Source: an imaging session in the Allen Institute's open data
# A motor cortex cell that earned water without answering the cue

A mouse whose water depended on one cell in its motor cortex completed 95 of 100 trials. The task was made harder five times, yet the last trials were almost as quick as the first. This looks like mastery of a brain-computer interface. But the cell did not brighten when a trial began, and its signal would have done as well had the trials started at other moments. What changed was its standing level, over minutes. When that level dropped, the mouse failed. When it climbed late in the session, trials became fast and the mouse nearly stopped getting water, because the rules required a low signal before each new trial.

The event that did organise the signals in this patch of cortex was drinking. Nearly every recorded cell changed around the reward, in a repeatable pattern that ended with about half of them dimming. These signals are small, and may reflect tissue movement and blood flow as well as the firing of neurons. Everything measured here comes from one session in one mouse.

## The circuit and the task

The upper layers of motor cortex combine sensory and long-range input with local excitation and inhibition, and they drive the deeper neurons that command movement. Tying reward to a single neuron asks whether this network can find one of its own members and raise its activity on demand. In published work with this kind of task it can. Mice improve within tens of trials, the chosen neuron increases its activity more than the cells around it, and brief bursts produce most of the progress in the last second before reward ("Functional reorganization of motor cortex connectivity during learning", bioRxiv, 2026).

Here a water-restricted female, nearly six months old, was imaged with a two-photon microscope 120 µm deep in primary motor cortex, near the top of layer 2/3. The experimenter picked 29 presumed cells. They were recorded 58 times a second, for three minutes at rest and then for 26.5 minutes of the task. The mouse carried a Cas9 gene-editing transgene, but the records name no edited gene, fluorescent indicator or cell type, and do not say how much training she had. I assume that brightness reports calcium.

Each trial began with a sound. Whenever one cell, the conditioned cell, was brighter than its median resting level, a spout advanced towards the mouth, and the brighter the cell, the faster it came. The spout had ten seconds to cover 7 mm, and a lick then released water. After a success came a three-second pause, and the signal sent from the cell then had to stay low for 0.2 s. Only then did the spout withdraw, and the next sound followed about 0.75 s later. The spout command followed this cell alone, with a delay of about 40 ms.

The mouse collected 94 rewards. She usually began licking just before the spout finished its travel, and went on about seven times a second for 2.6 s.

## 1. The cells waver instead of bursting

Excitatory neurons in layer 2/3 typically show a quiet baseline broken by large, one-sided calcium surges. These cells mostly did not. In the median cell, the rarest upward swings reached 16% above the running baseline and the rarest downward swings 16% below it, where measurement noise alone would give about 11%. Leaving aside that noise and slow drift, the median cell fluctuated by 4.5% and the liveliest by 12%. The conditioned cell, at about 3%, was among the quietest.

A cell that can fall as far as it can rise has a standing signal to fall from. Continuously firing inhibitory neurons would behave this way, and two major classes, the parvalbumin and VIP cells, are known to fire at high rates in layer 2/3 of behaving mice (Cell Reports, 2016, in whisker cortex; PMC4850419). But cells with a bright, poorly responsive indicator would look similar as the brain moved, and so would cells swamped by light from surrounding processes. That these are interneurons is only a guess.

## 2. The conditioned cell gave the cue no extra drive

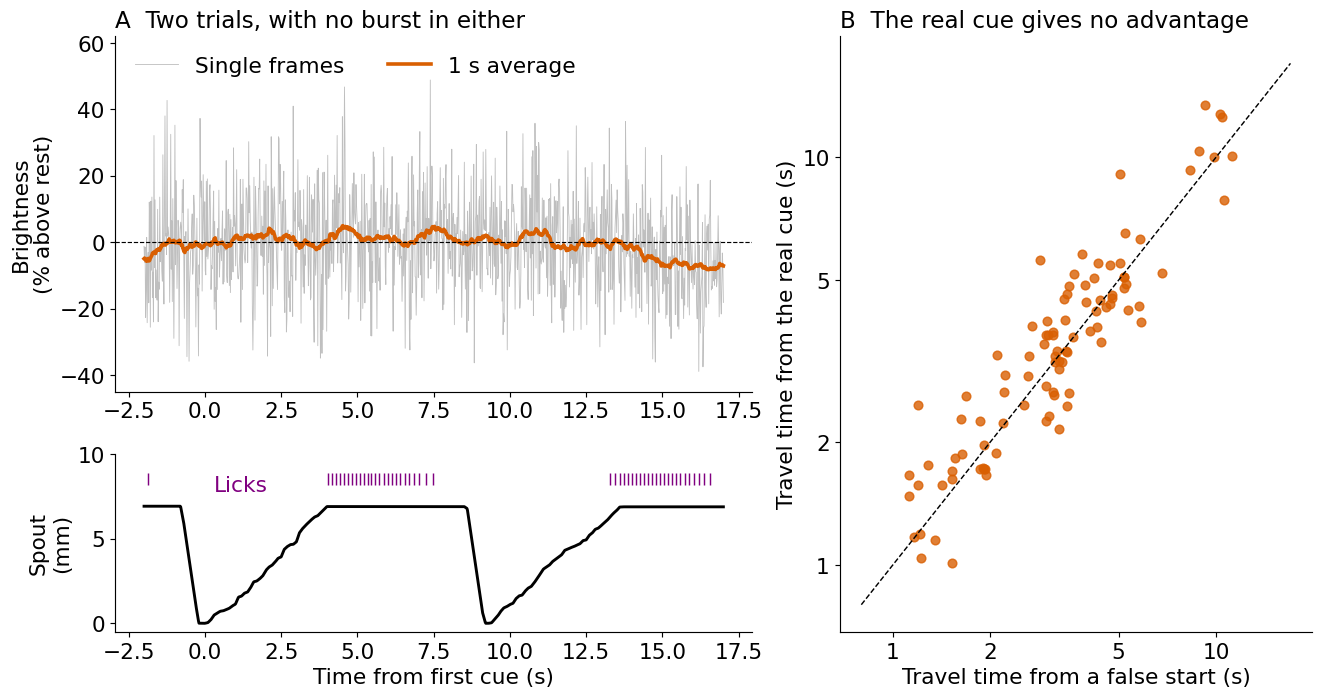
During trials the conditioned cell was 1.1% dimmer than in the pauses around them, drinking excluded (95% interval 0.7 to 1.5%). It was dimmer in the first, middle and last thirds of the session. The spout crept forward steadily, without the late rush described in other mice (panel A).

Had trials begun 4 to 20 s before or after the real cue, the same signal would have delivered the spout in time on 95% of them, matching the real success rate. Real trials were in fact about 6% slower than these false starts (panel B; times beyond 10 s are projected). Nor did the sound recruit the other cells. None brightened significantly just after it. The field as a whole brightened by 1.1% while the spout withdrew, then fell to 0.7% below its earlier level after the sound. These small changes may be mechanical, since the image became less steady the faster the spout advanced.

Much of what moved the spout was flicker. The cell's measured brightness varied by 13% from one frame to the next, and this made up 93% of its variance apart from slow drift. Across cells the flicker shrank with the square root of brightness, as the random arrival of photons predicts. Upward flickers advanced the spout and downward flickers did not pull it back, so noise added up to progress. It supplied just over half of the travel on the average trial, four-fifths between minutes 5 and 15, and none at the end, when the cell was bright. An imaginary cell with only the real cell's slow level plus random noise completes 92 trials, with travel times that closely track the real ones (correlation 0.93). The real cell's resting activity, recorded before the task, would have delivered the spout in a median of 1.9 s at the opening difficulty.

This suggests why no cue response appeared, provided the indicator could have shown one. Water came nearly every time whatever the circuit did at the cue, so reward had little chance to favour one pattern of activity over another.

## 3. A two-minute low state caused every failure

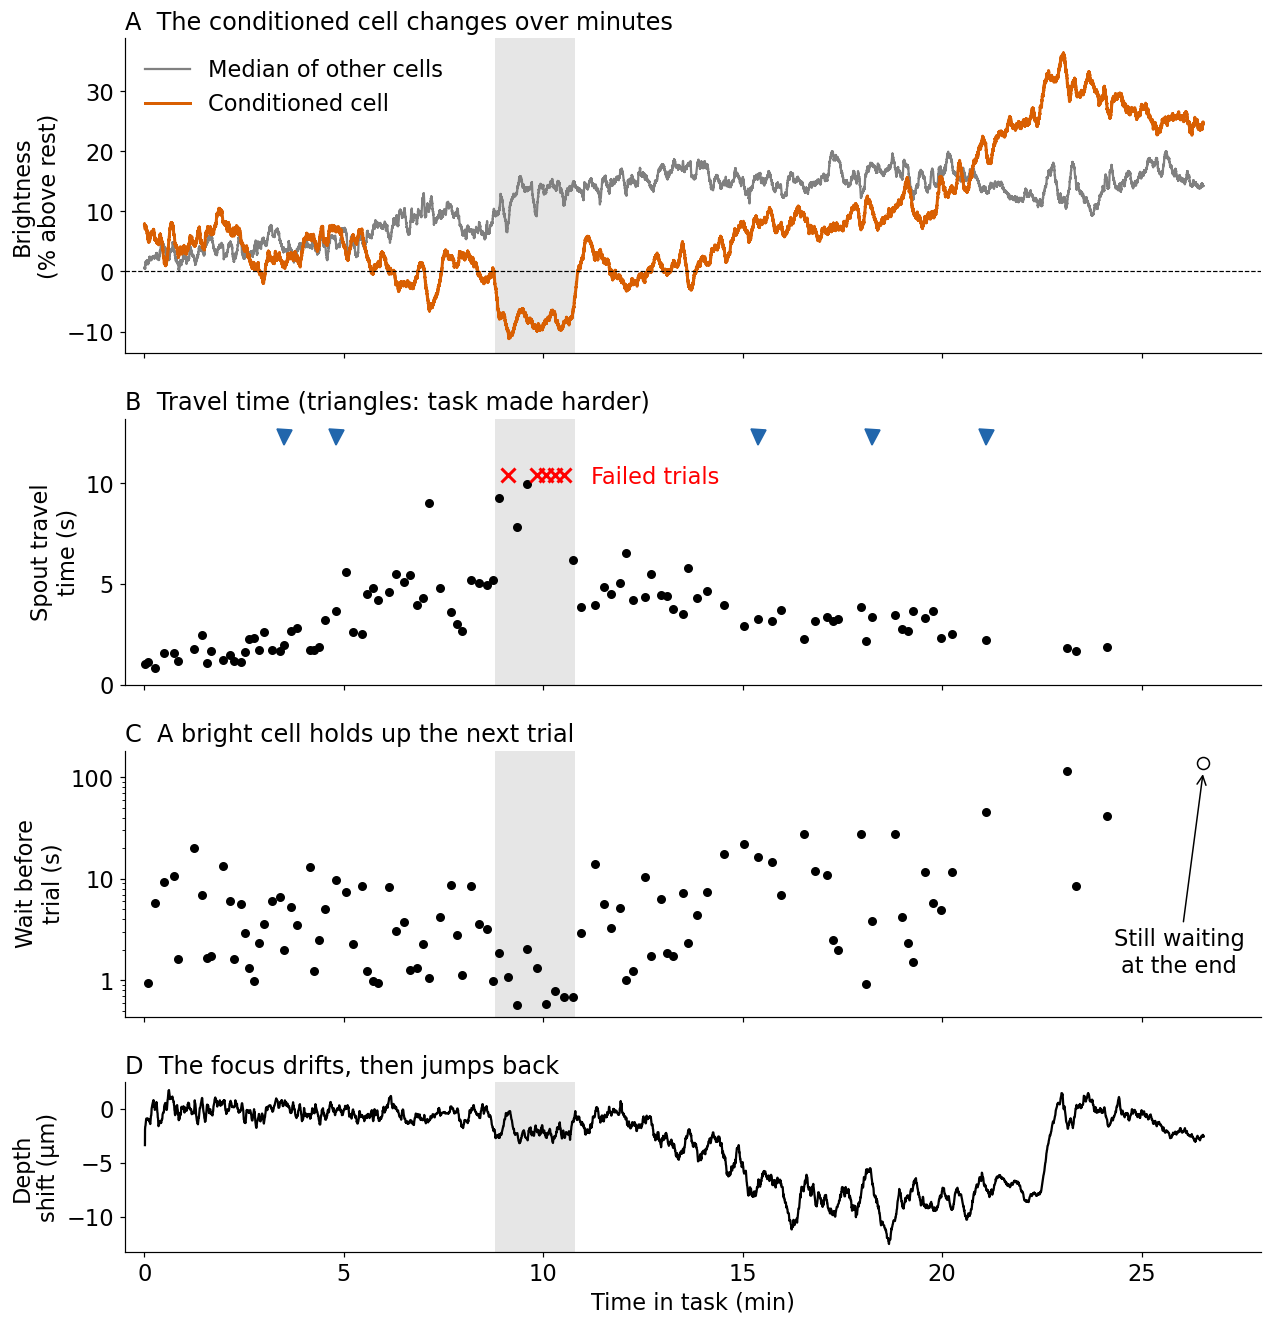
At 8.8 minutes, just as a reward arrived, the conditioned cell dimmed by 8% within a few seconds. It stayed low for two minutes and then jumped by 13% (grey band). All five failed trials fell inside this interval, and the three arrivals before the recovery took 7.8 s or more. Median travel time was 4.7 s in the trials before and 4.4 s in those after, with the difficulty unchanged throughout. Over that whole stretch of fixed difficulty, the cell's level between trials predicted travel time (rank correlation −0.70).

The field did not share the two steps. The median cell changed by about +1.5% at the first and −0.6% at the second. Estimated focus moved by about 1 µm, whereas a later shift of nearly 6 µm changed this cell by only 5%. A general loss of focus is therefore a poor explanation.

The recovery came a few seconds into a trial that followed four straight failures, which invites the reading that the mouse tried harder. It is a single event, however, and five other cells, which controlled nothing, showed changes at least as large within about half a minute at some point in the session. One possibility is that individual cells here switch between long-lasting levels of firing or of internal calcium. A local optical change over one cell cannot be excluded.

## 4. A late rise made trials faster and water scarcer

In the second half the conditioned cell brightened steadily, reaching 25% above rest by minute 22. The experimenter had reduced the spout's sensitivity 4.4-fold by then. Even so, the last four trials took a median of 1.9 s, against 1.6 s for the first 21.

The cell stayed bright between trials too, and from minute 21 it never met the requirement to fall quiet. The last four trials began only because the interface briefly froze on a low reading, an accident that started about two-thirds of all trials. The wait from the end of the pause to the next sound, a median of 3.6 s early on, became 46, 116, 8 and 42 s, and a final wait had lasted 140 s when imaging stopped (panel C). The mouse earned 29 rewards in the first five minutes and three in the last five. She had not stopped responding: after the wait of nearly two minutes she licked within 30 ms of the spout's arrival.

Was the rise learned? In favour, the cell gained 15% between minutes 15–19 and minute 22, while the median cell lost 2%. The focus had drifted about 8 µm between minutes 12 and 16 (panel D), but it changed little during this gain, and the cell stayed bright when the focus returned. Against, the rise ignored the cue and lowered the reward rate, and a cell that controlled nothing gained as much over the same minutes. Slow brightening was also common. From the first three minutes to the last three, 23 of the 29 cells brightened. The median gain was 10%, the conditioned cell gained 21%, and four cells gained more. A slow change in excitability or calcium handling, or in the tissue's optics, is the simpler account. If reward did push the cell upward, it produced a level that the circuit did not turn off when that would have paid.

## 5. Drinking brings a quick rise and a slower, broad dip

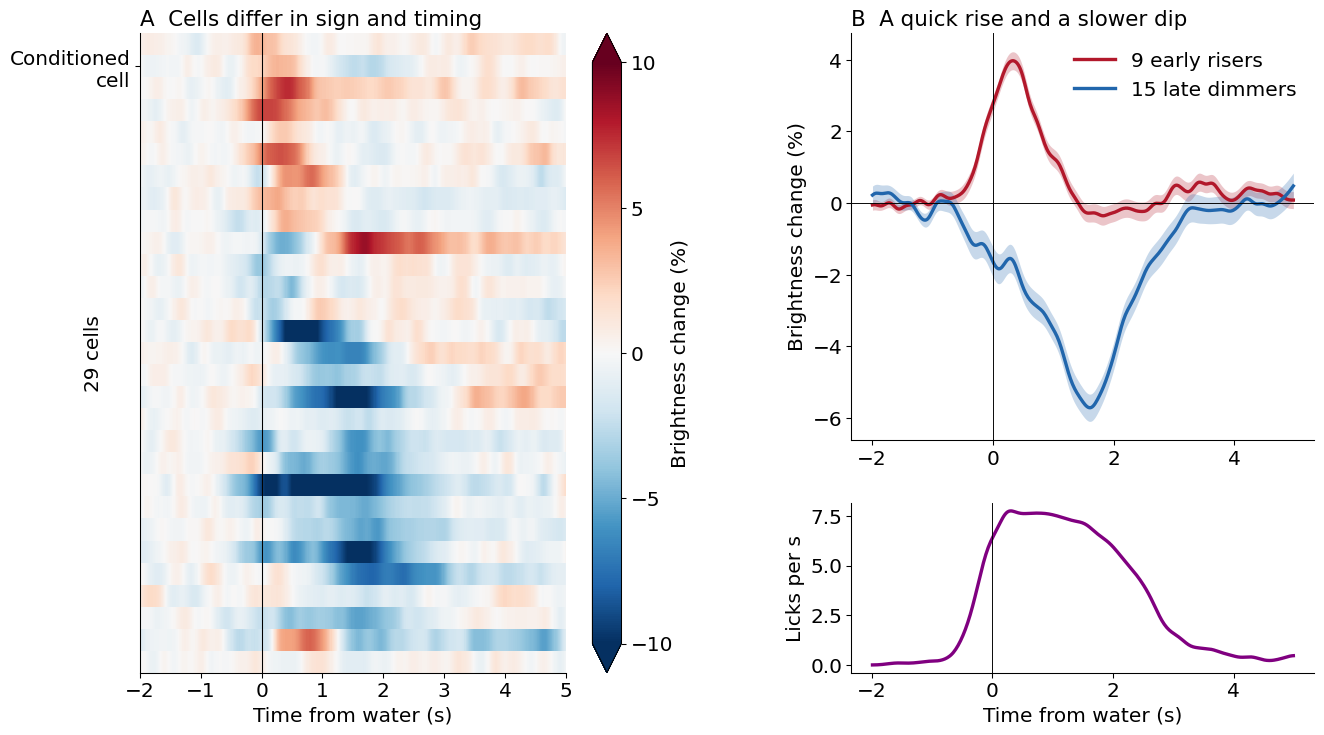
Of the 29 cells, 28 changed around the reward by more than randomly shifted reward times would allow. In the first 0.7 s after water, nine brightened, by a median of 2.8%, and 13 dimmed. The nine risers peaked together at 4.0% at 0.34 s and were half-way back by 0.8 s, although licking continued at full speed. Their rise began about a quarter of a second before the water, along with the first licks, so the taste of water cannot be what starts it.

Between 1.2 and 2.2 s dimming dominated. Fifteen cells were below their pre-reward level and only two above it. This group had also begun to sink before the water. It reached a trough of 5.8% at 1.65 s and had largely recovered by 3 s. The early rise and the late dip each appeared on 88 of 93 rewards. Their sizes showed no clear relation from one reward to the next (rank correlation 0.11), though single responses are noisy enough to hide one.

Cells differed in sign and timing (panel A, ordered on half of the rewards and showing the other half). One fell by about 12% at 0.8 s and was recovering while others were still sinking. Another dipped first and then rose by 8% at 1.7 s, against the trend of the field. The order of the cells' peaks and troughs repeated between alternate rewards (rank correlation 0.86). Most fell into an early or a late cluster, and two overlapping waves, mixed differently in each cell, accounted for 92% of the repeatable response. The conditioned cell joined both phases, rising 3.0% and then falling 1.5%. Its clearest trial-related increase thus came when the spout had already arrived.

One circuit reading is that input related to the start of licking briefly excites a minority of cells, while much of the network loses drive or is inhibited. There is a precedent: reward activates most VIP interneurons across the dorsal cortex, and these cells inhibit other interneurons (eLife, 2022; PMC9683790). This session identifies neither cell types nor connections, so it cannot say whether the risers cause the dip.

## 6. The dip keeps its own time and its own cells

The dip did not follow the length of the licking. It was half recovered at 2.3 s when licking bouts were short (2.1 s) and at 2.2 s when they were long (3.1 s). Sixty brief episodes of dry licking between rewards, mostly one or two licks, produced no dip. The one long dry bout, 20 licks at the end of a failed trial, did produce both phases, with a 4.8% rise and a 3.5% dip. That single case hints that launching a drinking bout is enough, without water.

The dip's depth varied across the thirds of the rewards, from 3.1% to 6.5% to 5.3%. It was thus deepest in the middle of the session, when trials were slowest, and averaged 6.8% after trials longer than 4.2 s against 3.5% after those shorter than 2.5 s. But most fast trials came in the first five minutes, and once the slow rise and fall over the session is allowed for, trial length predicted little (rank correlation about 0.1). A gradual change in the animal's state would explain the difference as well as release from effort would.

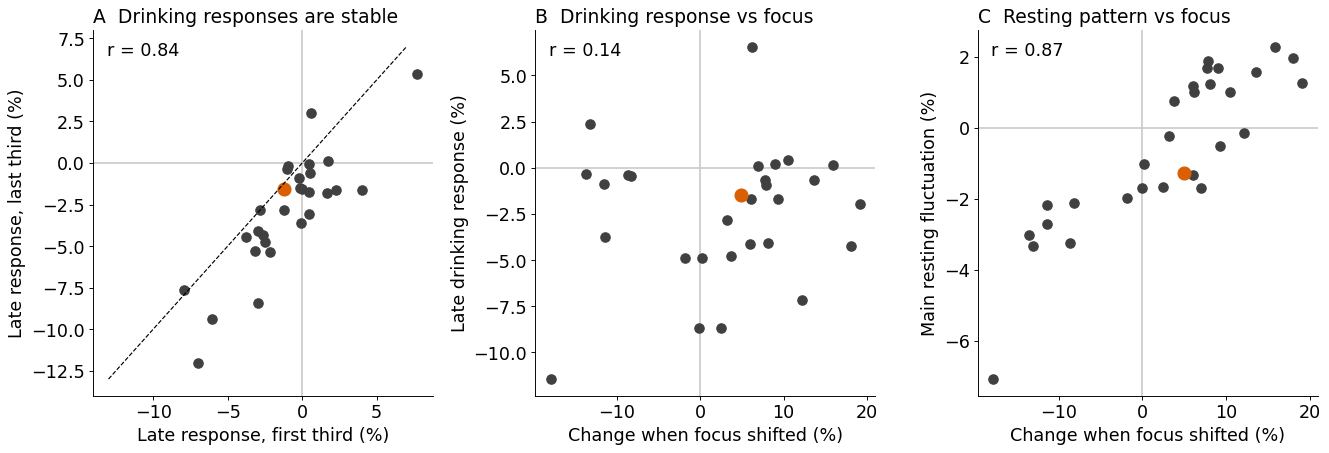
The cells largely kept their roles (panel A; the conditioned cell is orange). Their responses in the first and last thirds of the rewards correlated at 0.83 for the early phase and 0.84 for the late phase, and 16 of the 17 late responders kept their sign. The conditioned cell's early rise shrank from 4.0% to 1.7%, so being the source of water did not strengthen its response to water.

## 7. Tissue movement explains the main resting pattern, but not the dip

At 22.6 minutes the focal plane shifted by nearly 6 µm, probably as a correction for the earlier drift. Twenty cells brightened and nine dimmed, by a median of 8% in either direction. The shift revealed how each cell responds to a pure change of depth.

At rest, half an hour earlier, the cells had appeared to form two opposed groups, one brightening as the other dimmed. This was their strongest shared pattern, carrying 19% of the variance, and it could pass for two ensembles inhibiting each other. But a cell's place in the pattern was predicted by its response to the focus shift (correlation 0.87, panel C). The two groups are most likely cells lying slightly above and slightly below the focal plane of a brain that moves.

Drinking also moved the brain, by about 2 µm sideways and 1 to 2 µm in depth, and the microscope tracked this only coarsely. Each cell's sensitivity to movement predicted at most about a tenth of the differences between cells in the early response, or up to roughly a third without the most extreme cell. Displacement may therefore contribute to the early phase. The same sensitivities predicted none of the late response, which had no consistent relation to the direction of a cell's focus response (correlation 0.14, panel B). The late pattern was also nearly the same before and after the 8 µm drift (correlation 0.90). One caution remains. The six cells least affected by the focus shift dipped more than the rest, 5.8% against 1.6%. Well-centred cells would show a true signal best, but they would also lose most from blur. The image was, however, steadier during the dip than before the reward.

Blood is the strongest remaining rival. Dilating vessels absorb light, and neurons carrying an activity-independent fluorescent protein show behaviour-linked signals, with population averages near 1% and many individually significant cells (eLife, 2025; PMC12119086). A dip that peaks at 1.65 s and keeps its own time fits a vascular response. Uniform darkening cannot explain one cell brightening by 8% while others fall by 10%, but local vessel changes might. No record of vessels, pupil or body movement was available to settle this, or to test the role of arousal.

## What this session shows

This patch of upper motor cortex changed on two time scales. Over seconds, its cells followed a stable two-phase pattern tied to drinking, in which the shares of neural activity, displacement and blood flow remain unknown. Over minutes, individual cells wandered or stepped between levels, and one cell's level decided when the mouse succeeded, failed or waited. What the session lacks is the thing the task was built to produce, a rise in the chosen cell timed to the trial. A high success rate, and even improving speed under a harder rule, can occur without it.

